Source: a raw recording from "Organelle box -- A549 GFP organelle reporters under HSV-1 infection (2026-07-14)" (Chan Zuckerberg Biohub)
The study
Live A549 human lung adenocarcinoma cells, each well carrying one GFP-tagged organelle marker, are left uninfected or given mCherry-tagged herpes simplex virus 1 (HSV-1) at MOI 3 and imaged on a spinning-disk confocal. With this marker there are 32 infected fields (wells C5, D5) and 18 uninfected control fields (wells A5, B5). Fields of one well may overlap and are not independent replicates.

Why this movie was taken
It is one field of infected well C5 in a systematic collection, not chosen for what it shows. Top left: GFP-tagged PNPLA2, a marker for lipid droplets (maximum projection, which may not span the cells' whole depth). Top right: label-free phase, one plane. Bottom left: the virus's mCherry, which fills infected cells, one plane. Bottom right: Hoechst (DNA), one plane. Six frames, at 0, 3, 6, 9, 12 and 15 h after virus was added; cells can move, divide or detach unseen between frames. 0.351 µm per pixel. Fluorescence is reduced in size and shown at fixed contrast with gamma 0.7; the brightest parts can saturate. Bleaching, drift and focus are not corrected.

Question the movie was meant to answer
Do the PNPLA2 signal, cell shape, nuclear DNA stain and viral mCherry signal change over 15 h after virus addition and, if so, when and in which cells?

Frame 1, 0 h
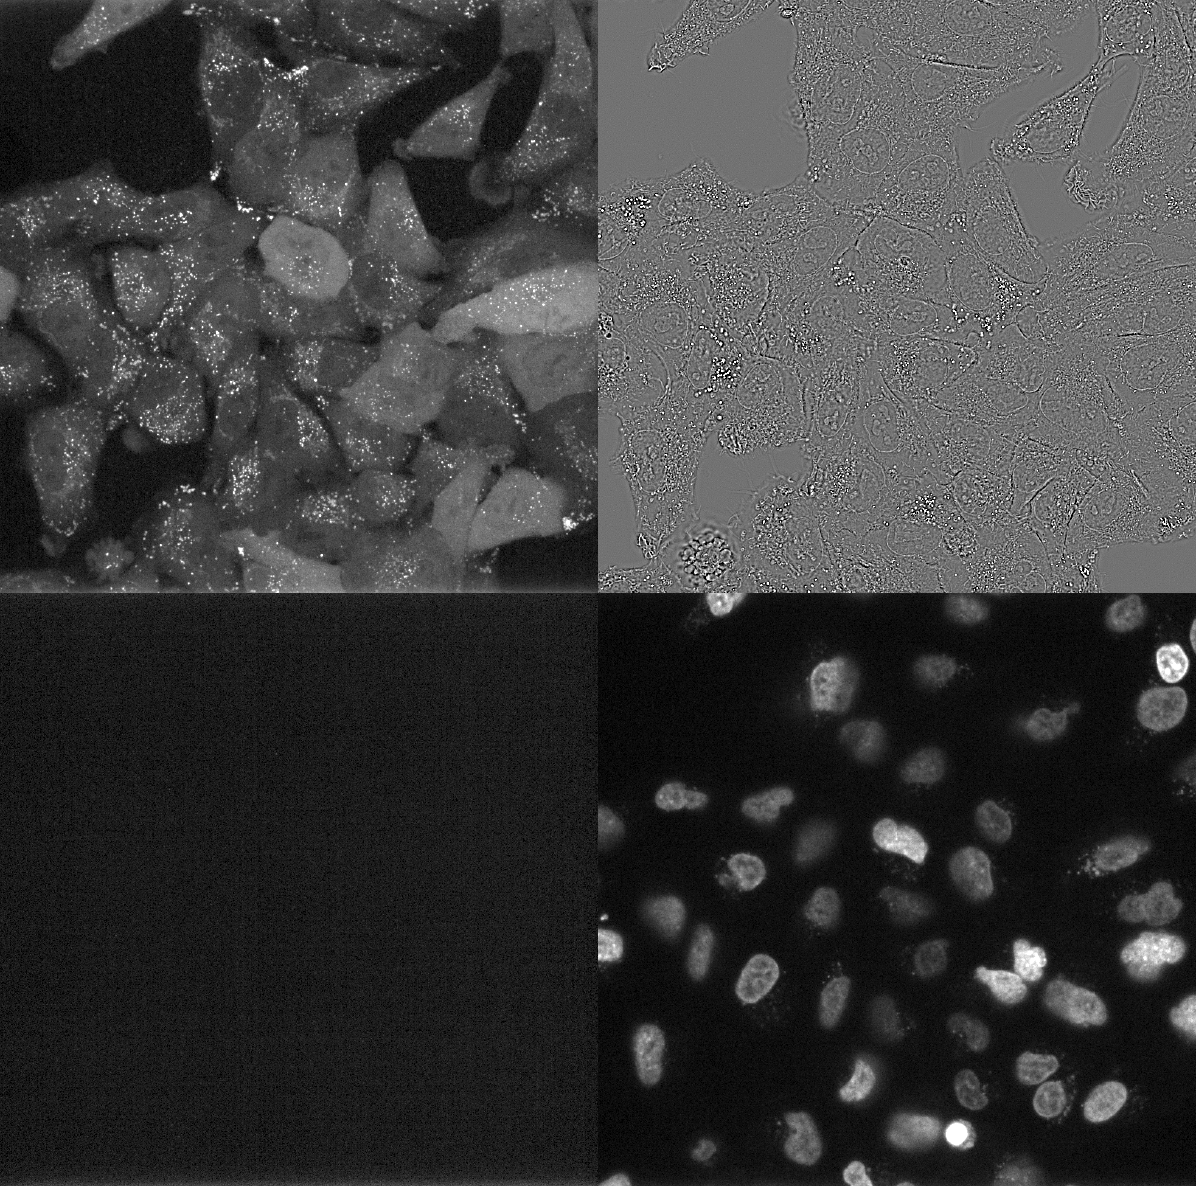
These A549 lung carcinoma cells store neutral lipid in droplets, and PNPLA2 (adipose triglyceride lipase, ATGL) works at the droplet surface, cutting triglyceride to release fatty acids for oxidation, membrane synthesis and signalling. The tagged lipase therefore reports both the droplets it sits on and the pool that is not on them. The experiment asks what happens to these pools once HSV-1 takes over. In other work, the virus fuses with the cell, its capsid travels to the nuclear pore, and viral genes are expressed in waves as replication compartments push host chromatin aside; mCherry should rise only after viral gene expression begins.

At 0 h the cells look like those in the uninfected fields. No cell shows mCherry above background, so no reporter has accumulated, though this cannot show whether virions have already bound. Most cells are spread and in contact, with bright PNPLA2 puncta scattered or clustered in the cytoplasm over a diffuse signal. That diffuse level differs greatly between neighbours, probably from unequal expression. Most nuclei are oval or lobed, with textured DNA and visible nucleoli in phase. One very bright, compact nucleus suggests an isolated death before any viral effect could show. A rounded cell with a knobbly, blebbing surface still has a dim, intact nucleus and PNPLA2 puncta, so it is stressed or loosely attached rather than clearly dying.

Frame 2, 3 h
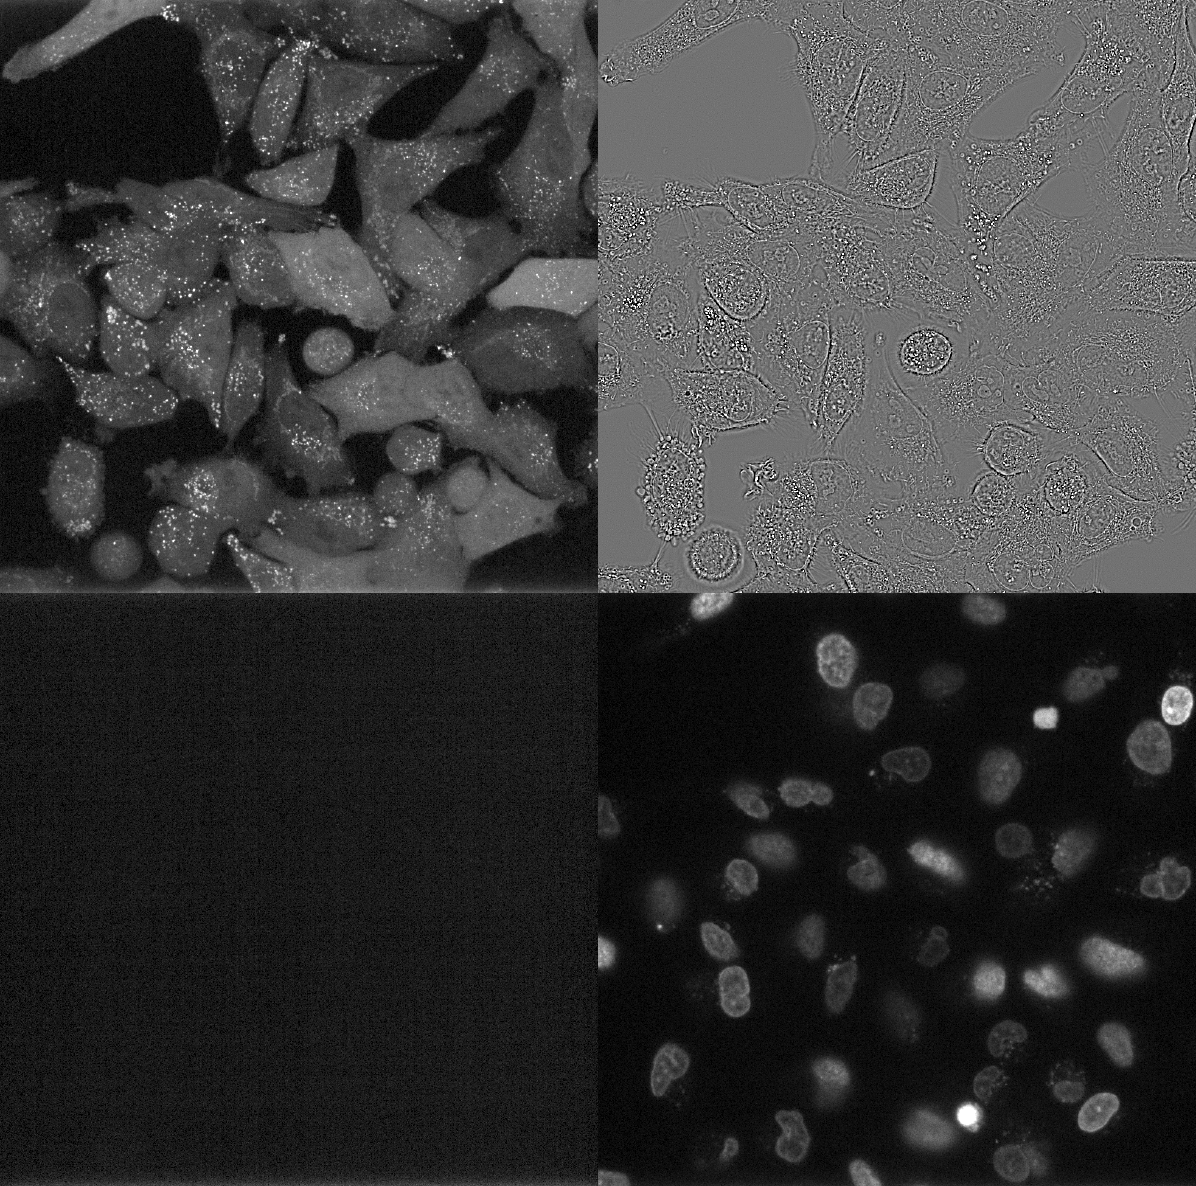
The infected culture has begun to loosen before any clear reporter appears: several cells have rounded up or drawn in their edges, opening gaps, and the area covered by cells falls from about 77% to 70% of the field. In the three uninfected fields compared, most cells stay spread at this time, so motility or imaging stress alone is a poor explanation. In other work, HSV-1 can start immediate-early expression by now, and entry alone can disturb the cytoskeleton, so this is probably an early effect of the inoculum or of infection not yet reported. Mitosis is unlikely for the rounded cells whose nuclei can be matched, since these show no condensed chromosomes. mCherry stays at background, apart from a trace over one smoothly rounded cell that is too weak to call by itself.

PNPLA2 puncta persist in most cells over a still uneven diffuse pool, with no consistent sign of droplet loss or growth. Already one reporter-negative cell carries a PNPLA2 strand hugging its nucleus, so perinuclear networks need no reporter. A few nuclei have dimmer, smoother interiors with a sharper DNA rim, but uninfected nuclei show this about as often, so chromatin displacement cannot be read yet. A second small, very bright nucleus with no matching rounded cell suggests another isolated death.

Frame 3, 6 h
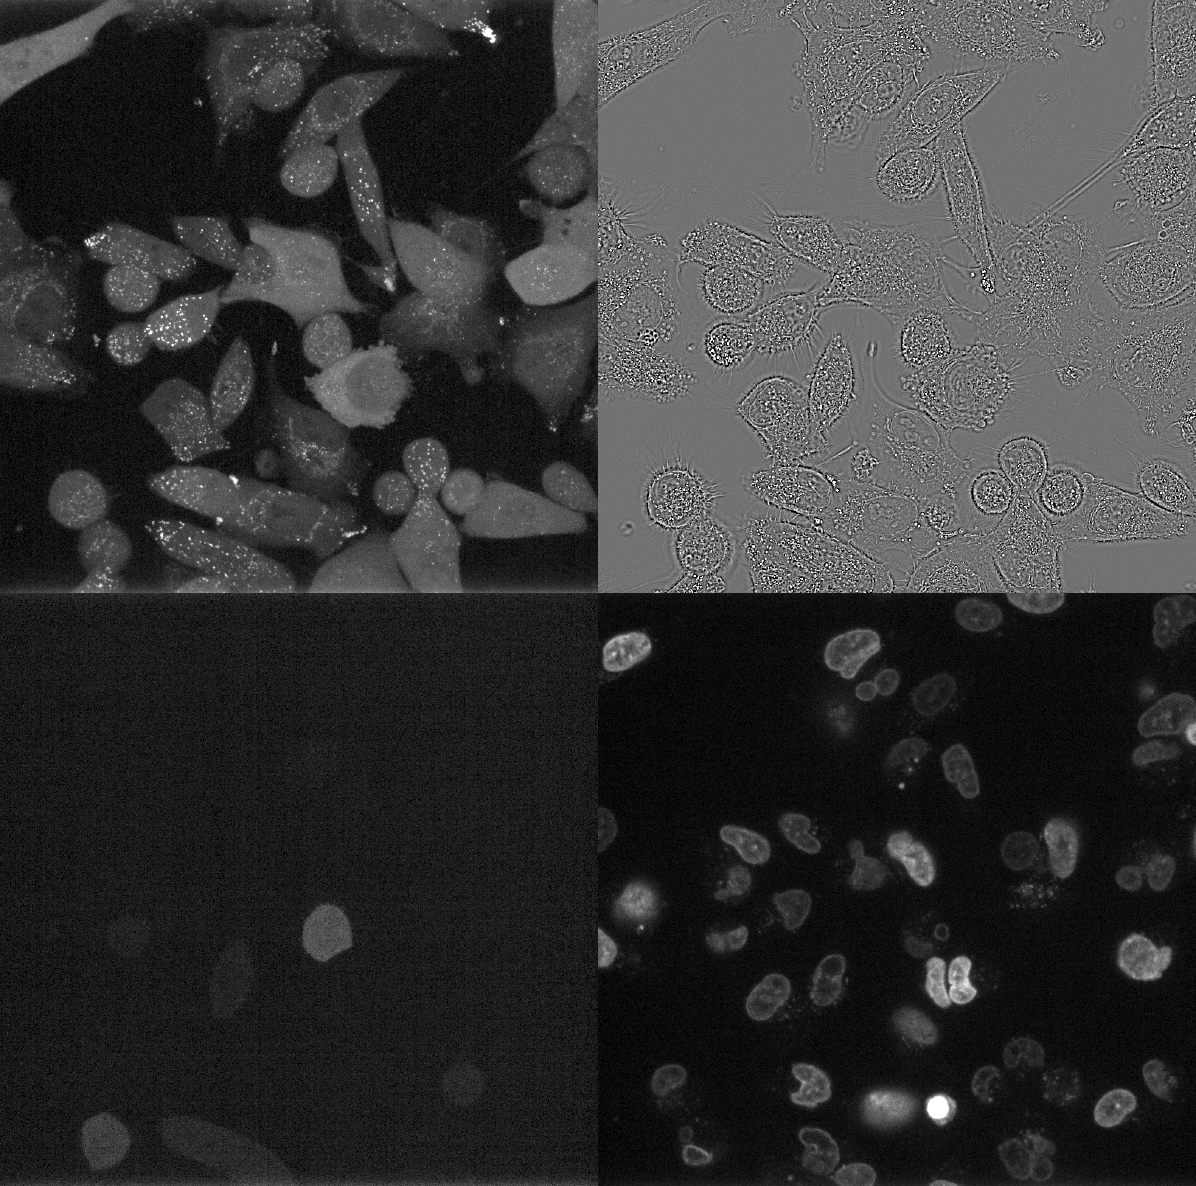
Viral gene expression has now produced detectable reporter, but only in a minority of cells and unevenly: mCherry is clear in one rounded cell, weaker in a round and an elongated cell, and barely above background in about four more. The weaker round cell is the one that carried a doubtful trace at 3 h, so its expression had probably begun by then. Probably cells differ in virus dose, entry time or pace of expression; onset differing by more than 3 h between cells is known from other work [PMC5671993], and mCherry-negative cells may still be infected.

The sheet has opened much further, to about half the field, with many cells rounded or spindle-shaped and fine retraction fibres marking lost attachment. Uninfected fields remain spread, so this contraction goes with virus exposure. The brightest mCherry cell and at least one faint one match cells already round at 3 h, so rounding preceded detectable reporter there. Yet several rounded cells are negative and two positive ones remain elongated, so shape and reporter are not tightly coupled.

PNPLA2 puncta persist in elongated positive cells and in the brightest cell. Across the field, however, bright resolvable puncta per nucleus have about halved since 3 h, against roughly a fifth in uninfected fields. Droplets or droplet-bound lipase may be falling, but rounding also stacks and merges puncta in projection. More nuclei look rim-bright, including about half of the mCherry-negative ones measured against about one in ten uninfected nuclei, so chromatin displacement has probably begun before detectable reporter, although rounding could contribute.

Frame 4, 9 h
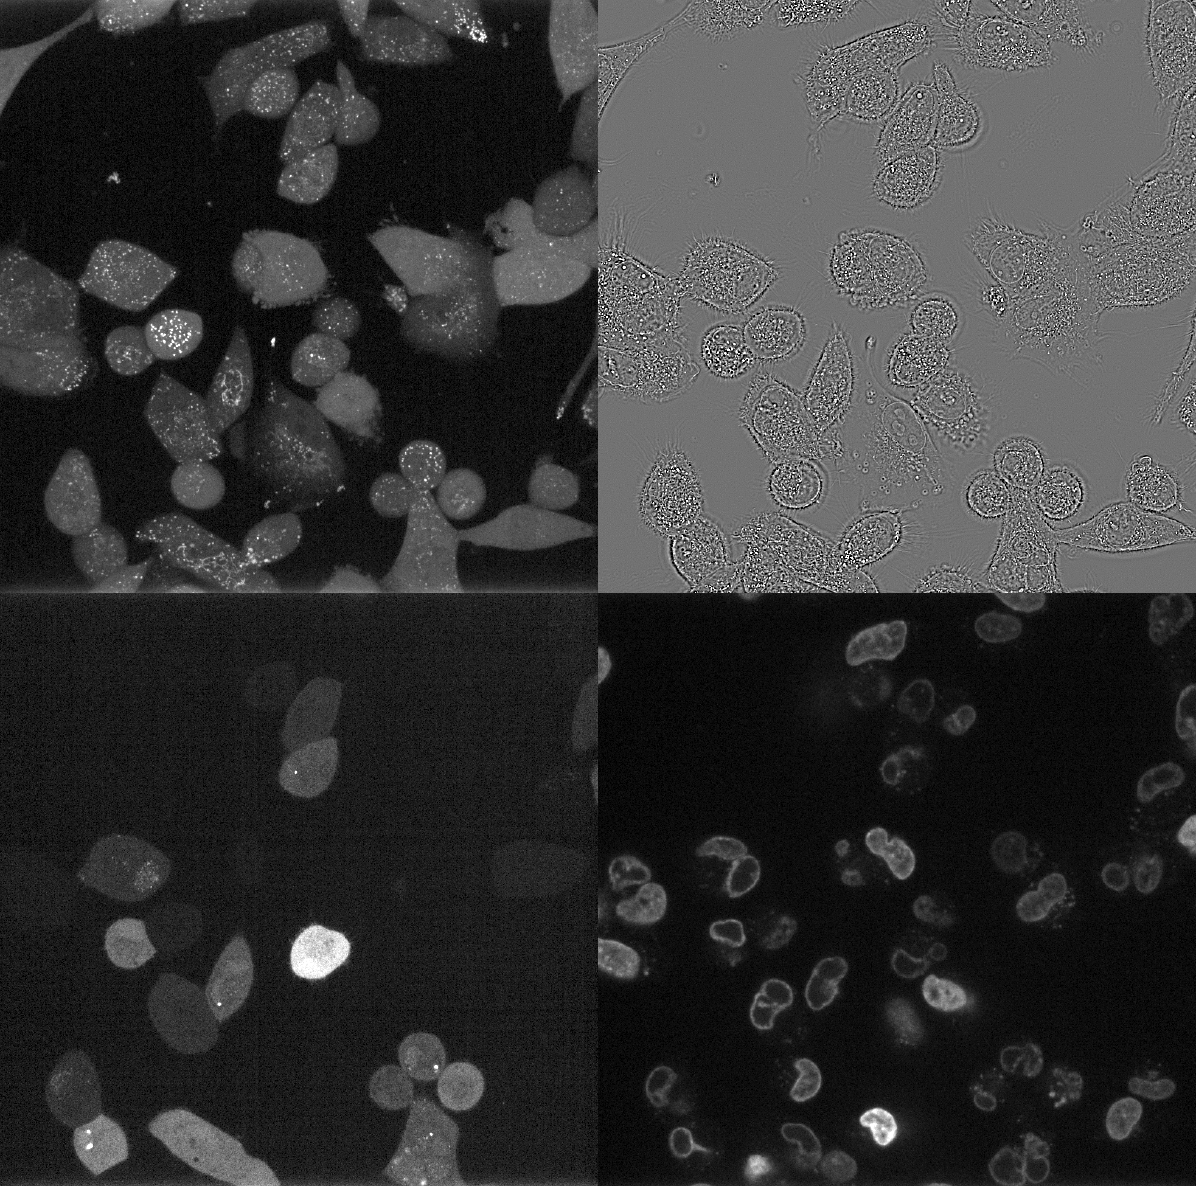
Viral gene expression has spread from a few cells to roughly fifteen clearly positive ones, with about six more near the detection limit, and every cell positive at 6 h is brighter, the first leader most of all. The rounded cluster that was mostly mCherry-negative is now positive throughout, so its rounding again came before detectable reporter. Other retracted cells remain negative. Small bright mCherry foci have appeared, and in one two-lobed or binucleate cell dozens of them fill the inside of a rimmed nuclear profile. Their nuclear position favours viral structures over cytoplasmic debris, though aggregated reporter remains possible. In the spindle-shaped cell mCherry is also somewhat brighter over its nuclear lobes than toward its tips, which are thinner.

The nuclear change now tracks infection much better. Many mCherry-positive cells, including a dim one, have dark nuclear interiors with DNA pressed into a thin rim, whereas several negative cells keep textured nuclei. This strengthens the chromatin-displacement reading; in other cells the rim forms as viral replication compartments enlarge [PMC6832731].

PNPLA2 puncta persist, but in the spindle-shaped positive cell and a larger elongated one they now form perinuclear chains or networks. Droplets may be clustering, or the lipase may be on ER-like membranes; uninfected cells also show fine perinuclear PNPLA2 networks, so this need not be viral. A newly rounded, barely positive cell has very prominent puncta, partly because rounding packs them in projection.

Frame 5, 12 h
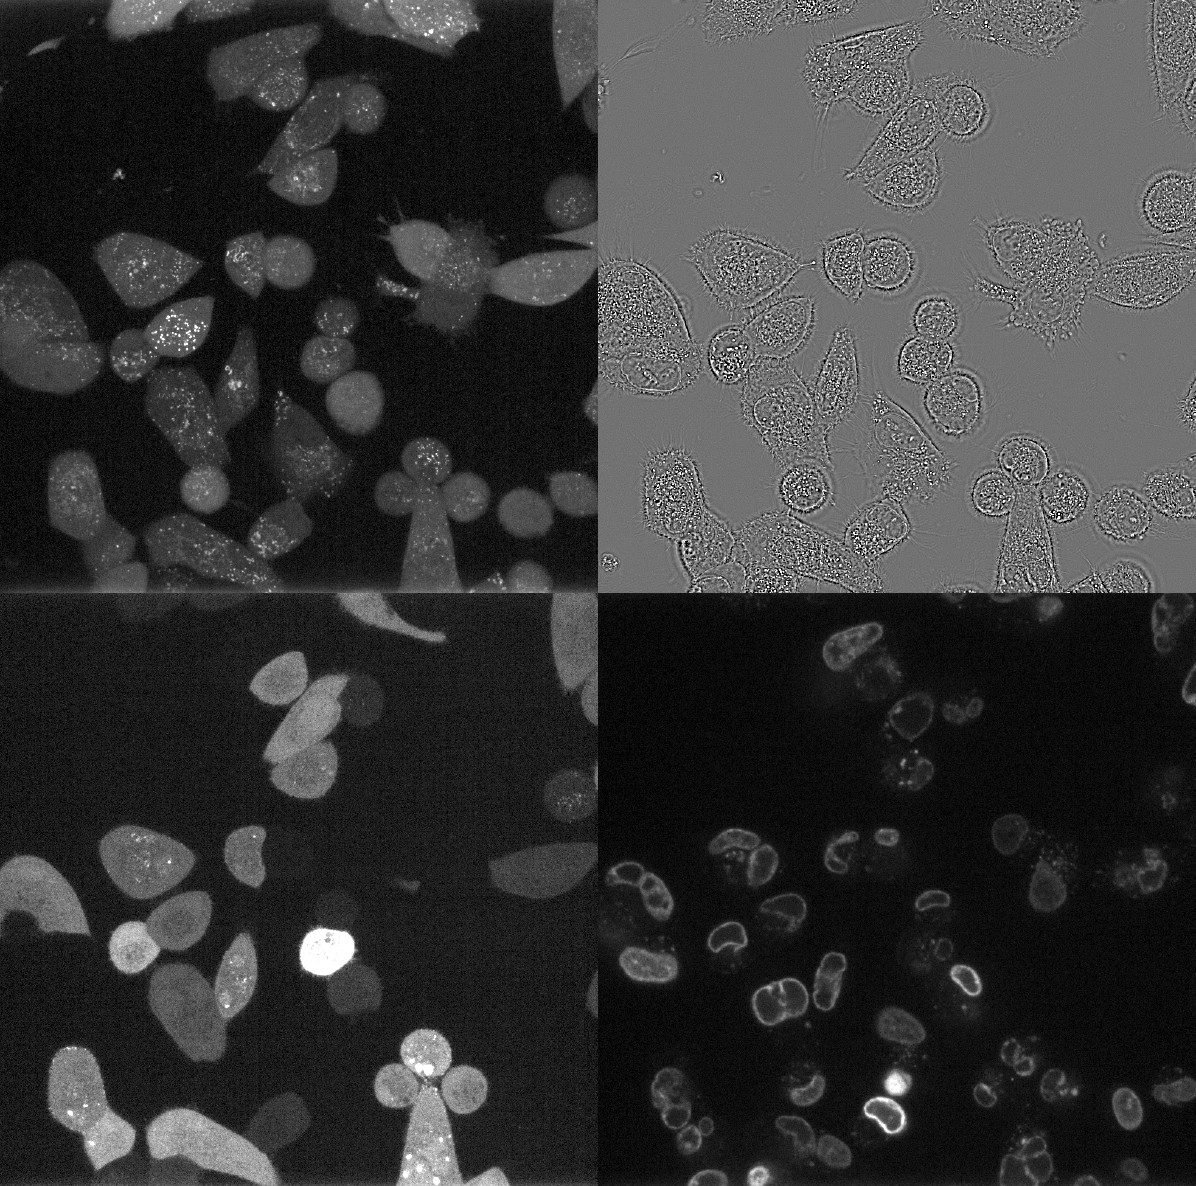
Infection now reaches most cells in the field: every cell positive at 9 h is as bright or brighter, and many former negatives show mCherry, so delayed expression or later entry has produced a second, still dim group. Several of these new positives catch the nuclear transition. Two cells with bright, textured nuclei at 9 h now have DNA rims around dark interiors with only faint mCherry, and one also rounded up. In the large pair, the strongly risen cell is rim-bright while its negative neighbour stays textured. Chromatin displacement thus appears around reporter onset.

Viral product is also gathering over nuclei: the spindle cell now has distinctly brighter mCherry over both nuclear lobes, and a long cell near the top shows a slight excess over its large nucleus. Small foci have multiplied in the spindle cell and rounded cluster. In the cell whose foci filled one nuclear profile at 9 h, many now lie between and beside its nuclear profiles, so they may have left the nucleus, although one plane cannot show the route.

Rounding is not always one-way: the puncta-rich round cell has re-spread while becoming clearly positive. A large negative cell has retracted sharply.

PNPLA2 puncta persist. The spindle cell's network is now a compact cluster, but the elongated cell's has become scattered puncta, and a negative cell also has clustered puncta. A link between networks and infection is therefore weak.

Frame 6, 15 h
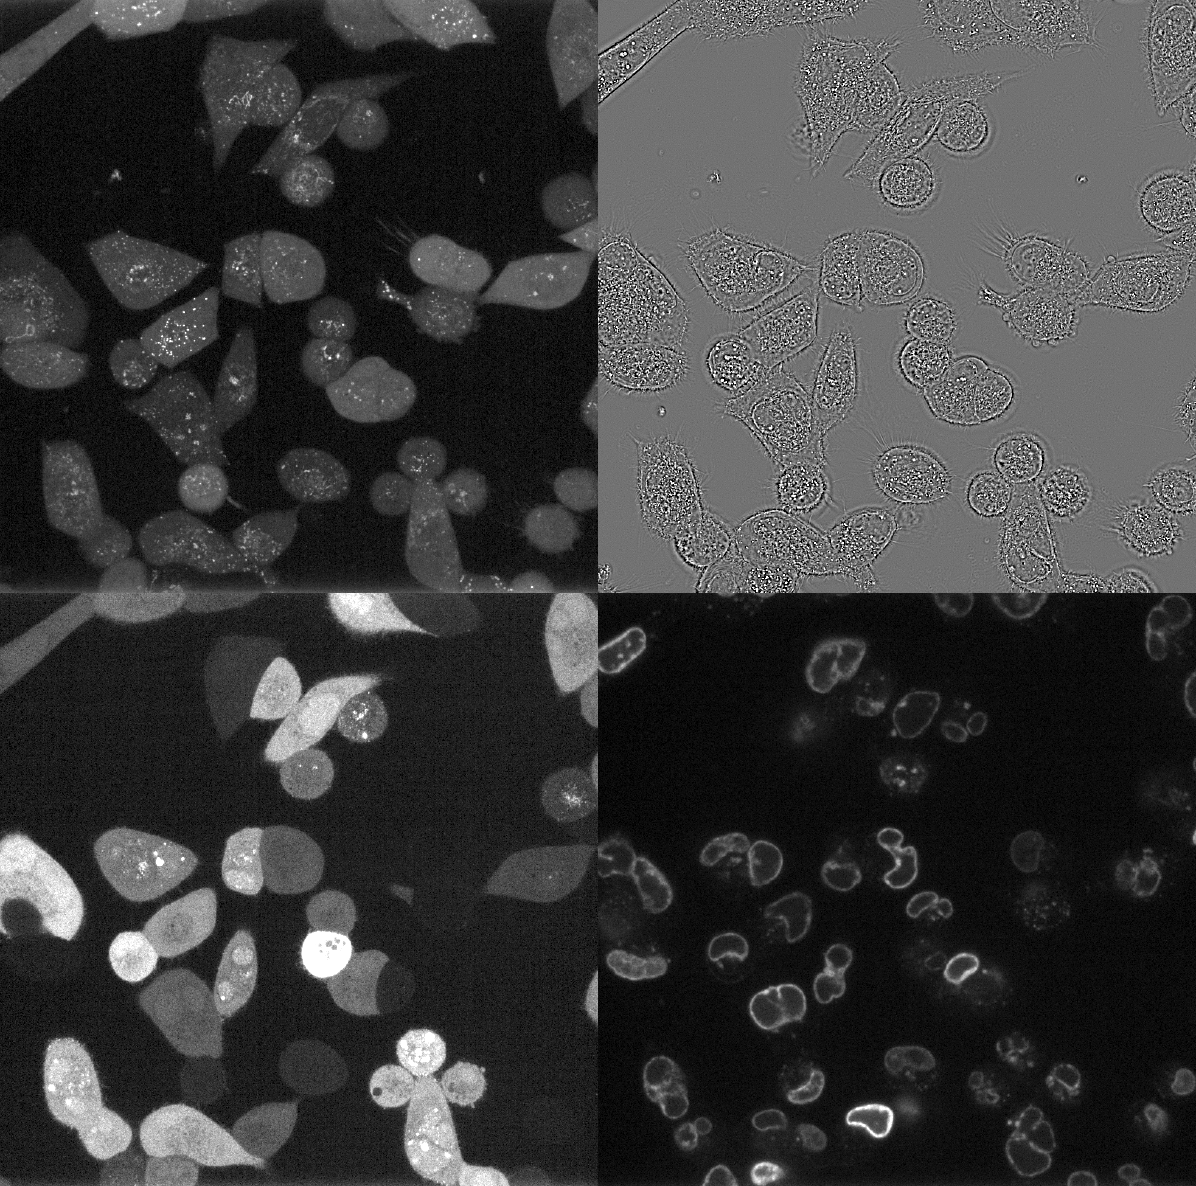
Late in this series, infected cells are still accumulating viral product rather than dying en masse: the number of nuclei has barely fallen since 0 h. mCherry has risen in most positive cells, and slower cells are joining: the round cell that was nearly negative at 12 h is now clearly positive, with a folded, rim-bright nucleus. It has also re-spread against its neighbour, a second sign that rounding is reversible.

Nuclear enrichment of mCherry has strengthened since 12 h. It stands about 1.5-fold above the surrounding cell over the spindle cell's lobes and about 1.3-fold over the long cell's nucleus near the top, and it now shows in the small positive cell touching the re-spread one. In the puncta-rich cell, by contrast, the mCherry-poor zone lies in the hollow of its C-shaped nucleus, probably a region crowded with organelles. Reporter or tagged viral protein is probably entering nuclei in some cells. Foci outside nuclei have also enlarged or appeared in more cells.

Of the retracted pair beside the leftover adhesion fragment, one cell is only now faintly positive and the other is still negative, so strong shape loss can precede reporter by hours and does not identify expression by itself. PNPLA2 puncta persist in both bright and dim cells. Bright puncta per nucleus are under a third of their starting number, but they also fall to about a third in the uninfected fields, so this late level does not show virus-driven droplet loss.

